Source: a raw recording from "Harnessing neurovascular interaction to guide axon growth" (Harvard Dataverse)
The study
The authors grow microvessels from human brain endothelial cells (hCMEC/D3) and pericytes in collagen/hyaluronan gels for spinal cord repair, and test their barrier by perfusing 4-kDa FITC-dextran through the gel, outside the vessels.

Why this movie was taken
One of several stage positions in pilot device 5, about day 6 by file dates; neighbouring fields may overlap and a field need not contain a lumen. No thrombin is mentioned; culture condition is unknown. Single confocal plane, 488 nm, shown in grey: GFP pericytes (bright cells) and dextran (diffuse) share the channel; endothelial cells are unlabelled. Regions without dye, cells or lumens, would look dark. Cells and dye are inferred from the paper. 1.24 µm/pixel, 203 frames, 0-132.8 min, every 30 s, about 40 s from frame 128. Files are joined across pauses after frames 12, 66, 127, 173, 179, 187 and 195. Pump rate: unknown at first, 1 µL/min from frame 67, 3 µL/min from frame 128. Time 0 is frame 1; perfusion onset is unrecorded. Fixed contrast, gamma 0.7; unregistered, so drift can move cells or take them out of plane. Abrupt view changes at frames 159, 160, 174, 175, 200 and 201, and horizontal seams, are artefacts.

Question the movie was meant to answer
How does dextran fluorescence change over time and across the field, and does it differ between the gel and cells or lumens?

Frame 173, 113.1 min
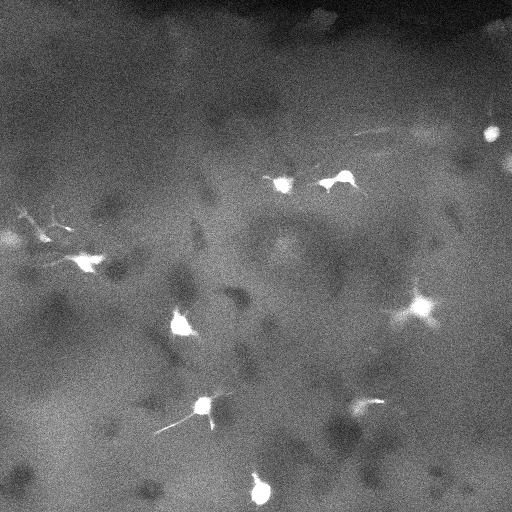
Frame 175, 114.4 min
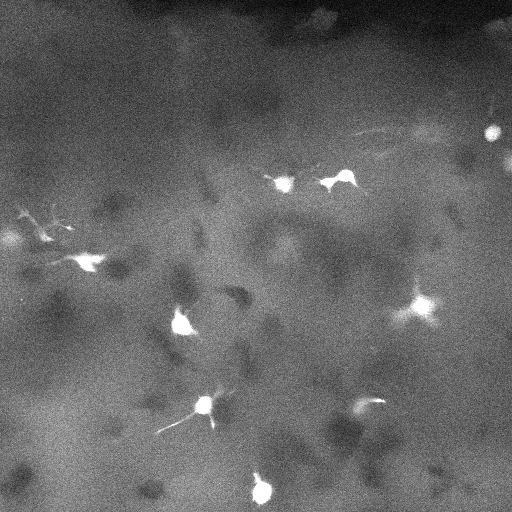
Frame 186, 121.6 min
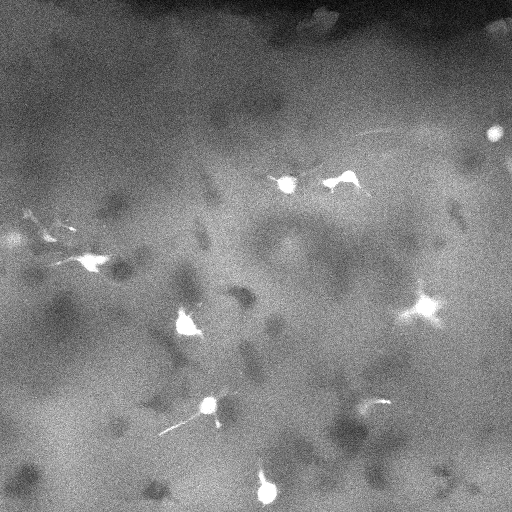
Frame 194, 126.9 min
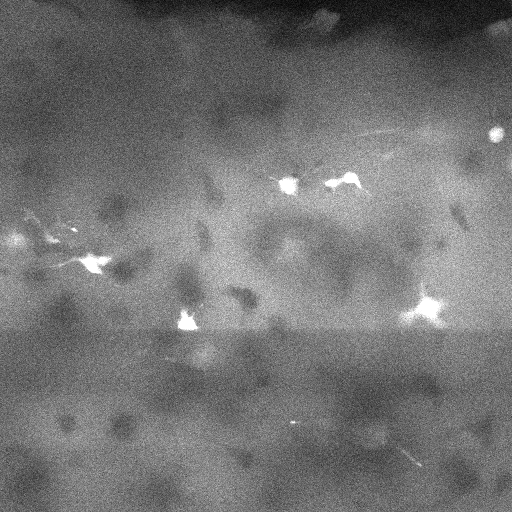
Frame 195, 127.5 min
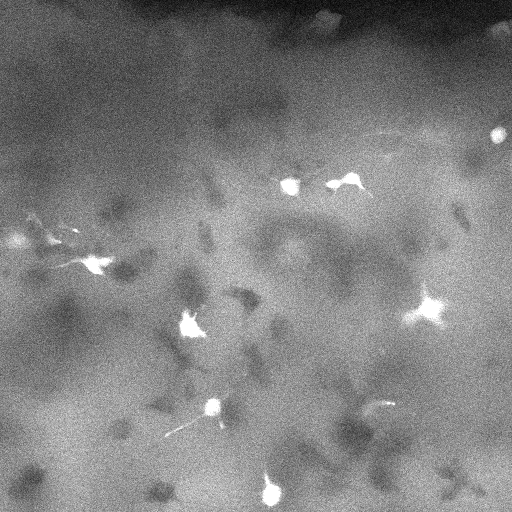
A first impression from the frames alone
Late device-wide dextran surge with no listed pump change. Frames: after slow filling, the matrix brightens sharply between frames 179 and about 190, much more on the right than in the lower left, and then holds. The listed change to 3 µL/min about 50 frames earlier had no clear effect. Inference: delivery probably changed through delayed flow, relief of a blockage, a new path around or through the gel, or a fresher source. It also shows that the slow phase was limited by supply or path and was not close to the final concentration. The surge follows a file join, so a changed acquisition setting is a competing cause, though unequal fold gains argue against gain alone.

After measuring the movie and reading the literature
Late dye surge came as the gel moved
In one device, after almost two hours of slow filling, dye rose quickly through all four imaged fields within about five minutes, just as the gel shifted several micrometres along the dye's direction of travel, so flow probably jumped at that moment although no pump change is listed.

What caused the surge was not tested directly: no flow, pressure, inlet-dye or laser record exists here. What follows is read from one event in one device.

The gel filled slowly with dextran for almost two hours and then quickly. In field 13 the matrix brightened at 0.39 units/min before 115.6 min, at 5.5 units/min from 117 to 120 min, and then stopped. All 4 fields of the device did the same, in 256 of 256 tiles.

This is unlikely to be an acquisition change. Little happens at the file join; the rise unfolds inside the next file and moves left to right in 4 of 4 fields, with lags of 0.9-1.8 min. Detector noise per signal is unchanged in field 13. Unsaturated bright spots gained less than their background in 12 of 12, 10 of 13 and 17 of 17 cases.

The first reader missed that the gel moved. Of 46 bright patches, 44 shifted right by more than 1 px, the dye's own direction, with field medians of 3.6-6.9 um. The shift was nearly complete by 118.5 min, as dye reached its half-rise. By row bands it was uneven, from 0.8 to 4.8 px in field 13 and from 5.8 to 2.8 px in field 02, and no rotation was found. Patch by patch, however, that gradient is significant in only 1 of 4 fields. I infer a soft gel held near walls and dragged by fluid; flow deforming soft porous solids is established theory (PMC5454344).

The best explanation, at about 80%, is a sudden rise in delivered flow. Dye kept its left-to-right order. In fields 13 and 03 the surge repeats the spatial pattern of the preceding 35 min (r = 0.98, 0.97), but not in field 02 (0.41). Fresher dye alone would not move the gel, though it may have contributed.

The listed change to 3 uL/min did not speed filling in 3 of 3 fields and changed strain by at most 0.35 px, so it probably did not take effect in the gel when listed. An unlisted pump step, a hand intervention, or release of a blockage or leak remain open.

Some measurements do not fit neatly. A later shift at 126-133 min, with added strain, brought little dye; that would fit dye already at inlet level, but this is unmeasured. A 1 px movement preceded the surge, and first dye arrival brought no clear strain.

The paper describes 30 min at 2 uL/min and does not report this. Biologically it is an ordinary perfusion event; its use is to warn that elapsed time need not measure dye exposure.

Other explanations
1. Laser, detector or offset change at the join: about 2%. Against: gradual rise, left-right delay in 4 of 4 fields, unequal fold gains. Noise variance per signal is unchanged in field 13 (2.359, 2.370); this tests detector gain, not laser power. Contrast of unsaturated bright spots rose less than the local background in 12 of 12 spots in field 13, 10 of 13 in field 02 and 17 of 17 in field 03; 3 of 13 in field 02 matched or slightly exceeded it, and some spots are probably gel texture.
2. Stage, device or focus movement that changes brightness: about 4%. Earlier near-uniform vertical steps (about 3 px near 94-100 min, about 6 px near 69 min) brought no surge. A handling event could still have caused both shift and flow change; it explains part of the movement at 126-133 min.
3. Fresher or more concentrated dye at unchanged flow, including late arrival from dead volume: about 10%. It explains rise and plateau but not the simultaneous shift. It may have acted together with more flow.
4. New path around or through the gel: about 3%. Against: same left-to-right order in 4 of 4 fields; the spatial pattern agrees clearly in 2 of 3 fields with enough tiles.
5. Cell-driven barrier change: about 1%; it is the bulk matrix outside vessels that fills.
Within the main explanation, a delayed response to the 3 uL/min setting (compliance, blockage) is possible; the flat 30 min followed by completion in 5 min favours release or intervention over smooth compliance.

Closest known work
Nearest opened: PMC5454344 (passages): theory that pressure-driven flow deforms a soft porous solid. Same principle; differs in radial geometry, theory only, no dye or cells.
PMC10539030 (passages opened): syringe-pump and constant-pressure flow through collagen gel, velocity from photobleached dextran. Same kind of system; no dye surge with gel shift in the passages read.
PMC7617951 (passages opened): collagen gel chip under advection and diffusion; notes that with syringe pumps chip pressure depends strongly on downstream resistance. Steady gradients, not an unplanned step.
PMC10994990 (passages opened): start-up delays of clinical syringe microinfusion. Known delay, different system.
PMC6379421 (opened): source paper, same assay, no such event.
PMC10673418, PMC7281095 (abstracts only): chip or air compliance delays syringe-pump flow.
Left as new: only that, in this one device, unlisted gel shift and dye surge coincide, so cell positions might flag flow changes.

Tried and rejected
- Photon-transfer test in field 14: unusable (high intercept, saturation); narrow after the surge in field 02.
- Surge compared with first filling (0-35 min): r = 0.18, -0.77, -0.46 in fields 13, 02, 03; the early spatial profile differs, so 'same pattern' is limited to 80-114 min.
- A single speed ratio between surge and first filling: dropped, since it depends on the definition of arrival.
- Field 14 column timing from whole columns: not ordered because of clipping; only 22 unclipped tiles used.
- Whole-frame registration jumps in some frames (field 13 at 117.9 min and around 100 min); band medians and patches used instead.
- Single-patch test in field 13: 2 of 11 patches moved 1 px or less, at (182,326) and (424,174); the second also shows a 2 px vertical shift and is probably a bad match, but it is counted.
- Absolute plateau between fields: not compared.
- Excerpting and projection: single plane, no projection or averaging in the movie. Joining files cannot make the rise, which runs inside one file. Fixed contrast and gamma were undone; clipping understates gains in field 14. A single plane cannot exclude small focus change with the shift.
- Nine literature searches: no report of this combination found.

